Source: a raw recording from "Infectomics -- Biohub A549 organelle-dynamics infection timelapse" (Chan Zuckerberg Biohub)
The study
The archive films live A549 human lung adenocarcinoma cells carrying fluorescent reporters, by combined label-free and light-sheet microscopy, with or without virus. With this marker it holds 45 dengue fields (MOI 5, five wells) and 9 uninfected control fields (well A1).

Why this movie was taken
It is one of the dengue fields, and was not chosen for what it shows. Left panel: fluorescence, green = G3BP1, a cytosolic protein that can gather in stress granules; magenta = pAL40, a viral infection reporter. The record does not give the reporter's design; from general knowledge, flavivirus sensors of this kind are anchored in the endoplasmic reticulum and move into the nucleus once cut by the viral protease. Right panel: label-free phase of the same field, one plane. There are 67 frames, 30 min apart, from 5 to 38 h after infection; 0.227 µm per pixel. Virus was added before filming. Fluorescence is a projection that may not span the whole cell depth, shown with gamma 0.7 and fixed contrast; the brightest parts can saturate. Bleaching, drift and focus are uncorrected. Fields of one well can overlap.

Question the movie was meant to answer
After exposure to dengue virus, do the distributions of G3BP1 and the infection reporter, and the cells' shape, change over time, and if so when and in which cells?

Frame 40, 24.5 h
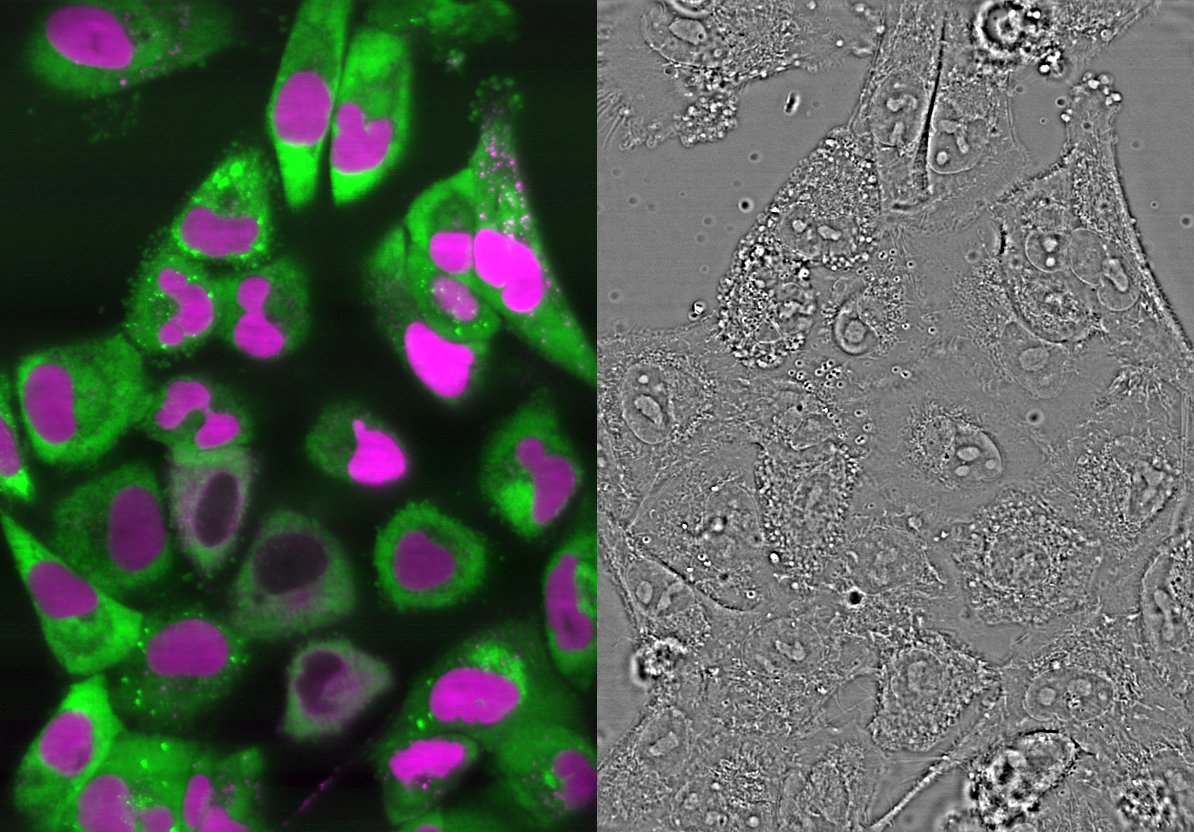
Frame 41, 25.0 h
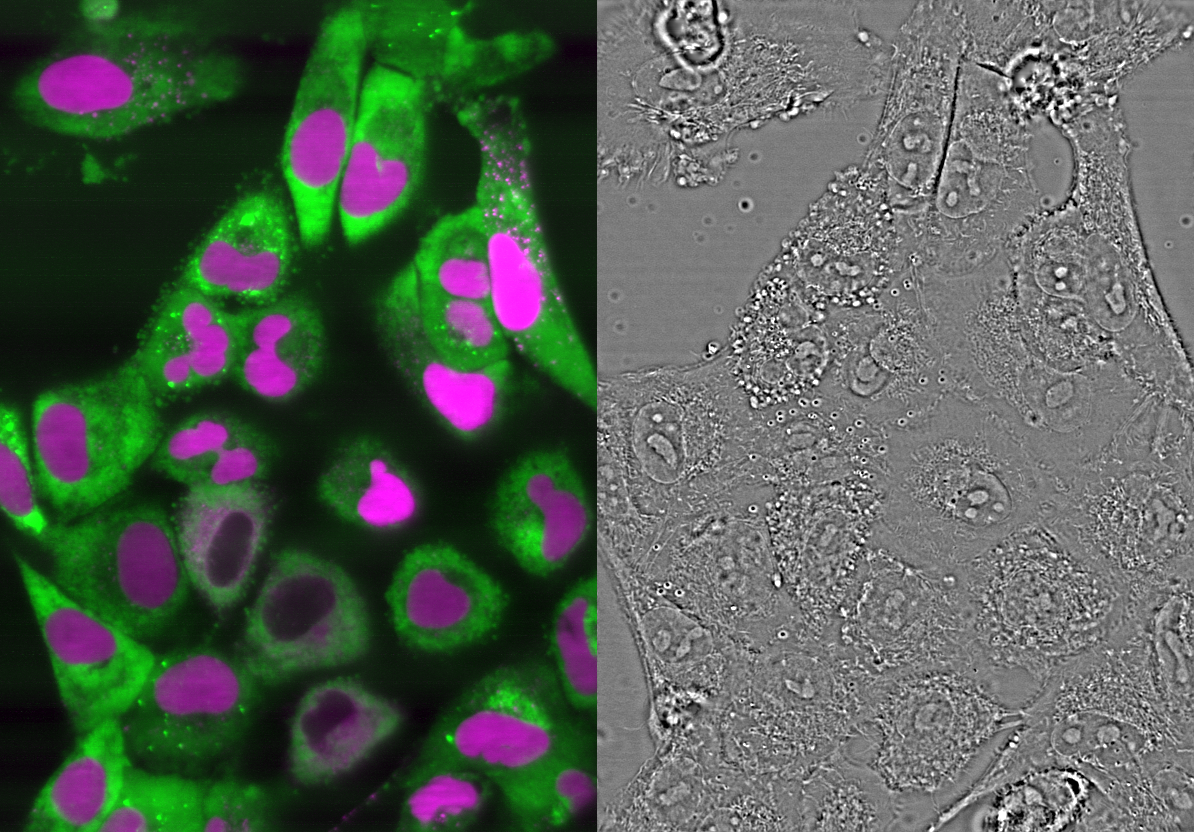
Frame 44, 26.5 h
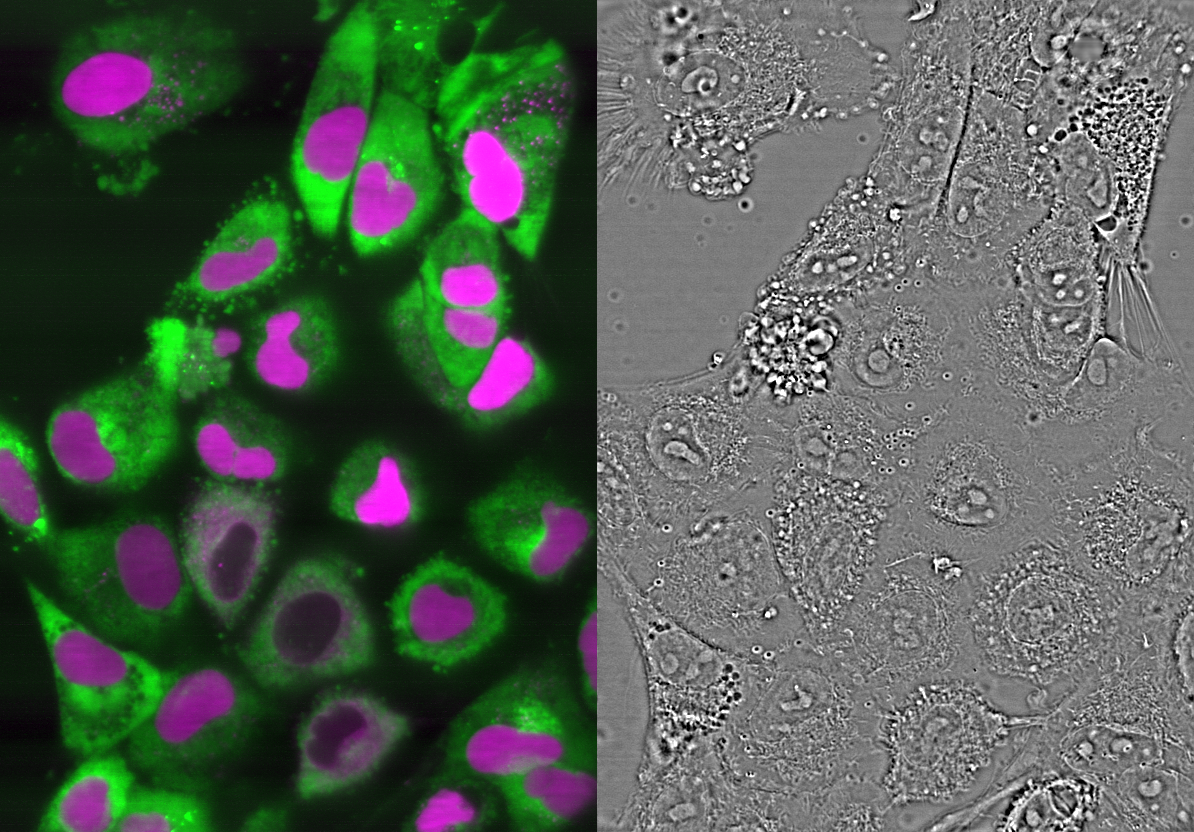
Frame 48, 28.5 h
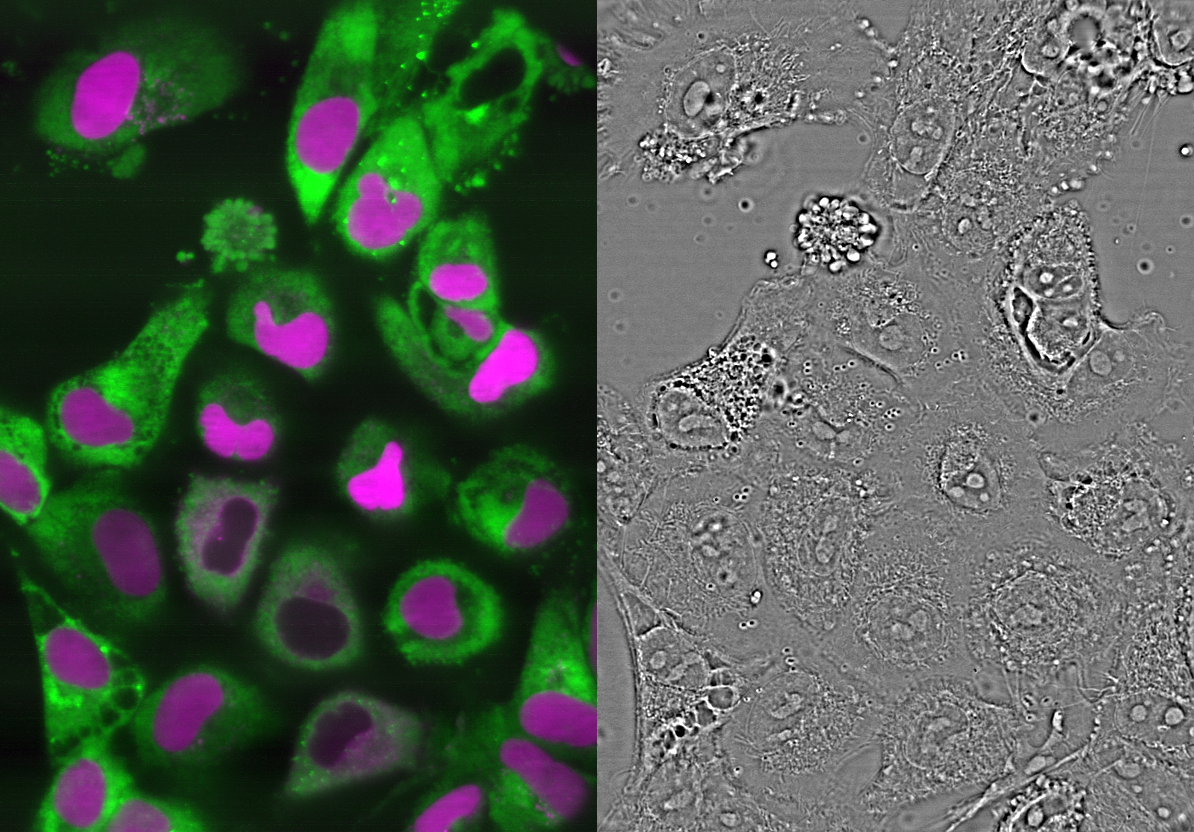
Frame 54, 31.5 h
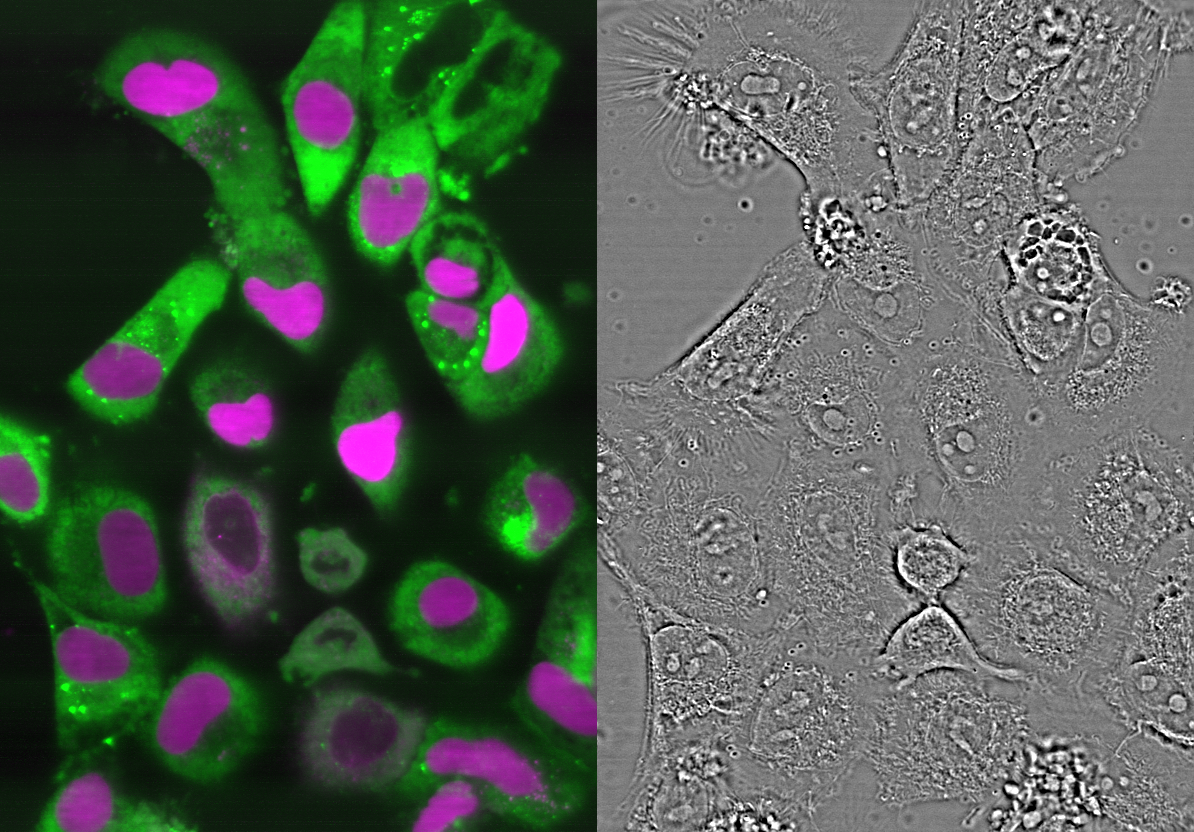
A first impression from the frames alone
Vacuoles arise in cells touching apoptotic remains, so they may come from eating infected corpses. Seen: the left cell extends into the site of the cell that died at 26 h. By 28.5-29.5 h that corpse is no longer distinct and the left cell is full of G3BP1-free holes. The lower-left cell vacuolates from 26.5 h at the place where the 16.5 h apoptotic remnant had persisted to about 25.5 h. The trio's top cell vacuolates at 30-31.5 h with loose G3BP1-filled fragments nearby. Known: epithelial cells can engulf apoptotic neighbours, and the phagosomes later shrink. Inference: some vacuoles may be phagosomes or macropinosomes, which would also explain why they resolve and why they are patchy, and would offer a route for virus to pass between cells. The notes considered only osmotic, endosomal or ER swelling. Weakness: corpses are common late, so contact could be chance, and the trio case is the weakest.

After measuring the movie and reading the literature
Vacuole bursts often occur without dead neighbours
In dengue-exposed lung cells, many clear bubbles appear across a cell within about an hour and usually fade within hours, and since 9 of the 15 such cells examined touched no dead cell, eating dead neighbours cannot be the general cause, although a weaker link with dead neighbours is not excluded.

Untested first: nothing here marks ER, endosomes, fluid uptake or corpses, so what the vacuoles are is inference. A baseline count of corpse contact, added on review, leans toward the first reader without being significant.

Seen: the three named cells do fill with holes. The left cell has none at frame 47, 13-23 at frames 48-50 and none at frame 52, in fluorescence and phase alike. The lower-left cell starts at frame 44 and the trio's top cell at frame 51. A projection could only weaken such holes, and single-plane phase shows the same ones.

Two of the three touch a corpse. The left cell's corpse breaks up over frames 45-47, so some uptake is possible. But a remnant remains outside; its vacuoles are not biased toward the corpse (78-81% against 73-85% of cytoplasm) and hold no bright reporter; and the right-hand neighbour under the corpse stays clear to frame 58. In the lower-left cell the remnant was still there at onset, after hours of contact. The trio's cell met only blebs.

Bursts occur in 3 of 3 other dengue movies and in neither of 2 controls (30 phase frames). By eye, unblinded, 5 of 15 vacuolating cells touched corpse material, 9 did not, 1 was uncertain. The B2 centre cell forms a ring of vacuoles with no corpse in contact and returns to normal texture. So contact is not required. In four matched frames, contact was 4 of 10 in vacuolated and 12 of 79 in other cells (p = 0.08; 18 of 79 with uncertain contacts, p = 0.26). Contact may still favour vacuolation, or dying and vacuolating cells may share an infection stage; this sample cannot decide.

Best explanation (inference, about 70%): swelling of the cell's own compartments. The nearest paper opened, a review, reports ER-derived massive vacuoles in Zika-infected cells ending in death; dengue vacuolates blood monocytes; airway epithelium can engulf apoptotic cells. What may be new is that 11 of 15 cells lost the vacuoles while alive and 1 died. Granules followed clearly in 4 of the 11, so no fixed order is shown, and the puncta count did not support one. Corpse eating as the general source, and virus passage by it, is not supported; a role in a minority of cells stays open.

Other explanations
1. Corpse phagosomes as the general cause: about 5%; for a minority of cells, about 10%. For: left cell reaches into the corpse site; 4/10 vs 12/79. Against: 9 of 15 without contact; remnant still outside; right-hand neighbour under the corpse stays unvacuolated to frame 58.
2. Corpse contact or released material as a trigger, without eating: about 15%, may overlap with own-compartment swelling. For: same counts. Against: not significant, unblinded; dying neighbours may simply be at the same infection stage.
3. Macropinosomes: about 12%. For: clear, short-lived. Against: appear deep and all round the nucleus. Needs a fluid tracer.
4. Display or projection artefact: about 3%. A projection cannot make dark holes in solid cytosol and only lowers their contrast; phase, a separate single plane, shows the same holes. Onset differs between neighbours, so focus, spliced frames or gamma do not explain it. Light damage: controls filmed the same way show none.
5. Lipid droplets: unlikely from merging and rapid loss; inference.

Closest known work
Nearest opened: PMC6971992 (passages), review of Zika virus and the ER. It describes, from Monel 2017, time-lapse and electron microscopy of massive ER-derived vacuoles ending in paraptosis-like death. Same: flavivirus, live imaging, massive vacuoles. Differs: Zika, organelle identified, ends in death. Left as possibly new: dengue in A549, vacuoles that fade in living cells. Monel itself was not read (a check failed).
PMC8121593 (passages opened): dengue exposure vacuolates monocytes in whole blood (82.5% vs 24.1% mock). Differs: blood phagocytes, stained fixed smears.
PMC7448217 (passages opened): airway epithelial cells can engulf apoptotic cells. No virus, no vacuole burst.
PMC1082913 (abstract only): dengue in monocytes, huge vacuoles and phagosomes at 1-6 h.
PMC10837083 (abstract only): neighbours take up Salmonella-infected gut cells.
PMC4355371 (abstract only): hepatitis A 3C protease vacuolates endosomes and lysosomes.

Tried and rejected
Automatic vacuole counters also fired on blebbing, dividing and textured cells and were not used for rates; a check gave nonzero counts in controls too, and a check's printout was cut before them. The automatic corpse-distance test missed the obvious lower-left remnant and once outlined vacuoles; its distances are discarded (it placed the left and trio cells nearer than 95% of nuclei). In checks the 'RE' crop was centred on the wrong cell; the right-edge cell was judged from checks and the labelled field of a check (label 11). A check hole areas contain false positives before onset. Puncta counts went against a clean rise after the burst: left cell 31 at frame 47, 47 at frame 49, 30 at frame 52, 17-26 later; bright walls between vacuoles count as puncta. B3 frame 42 is empty. One vacuolating cell in A3 (beside the low-left pair) and others without the reporter were seen but not counted.

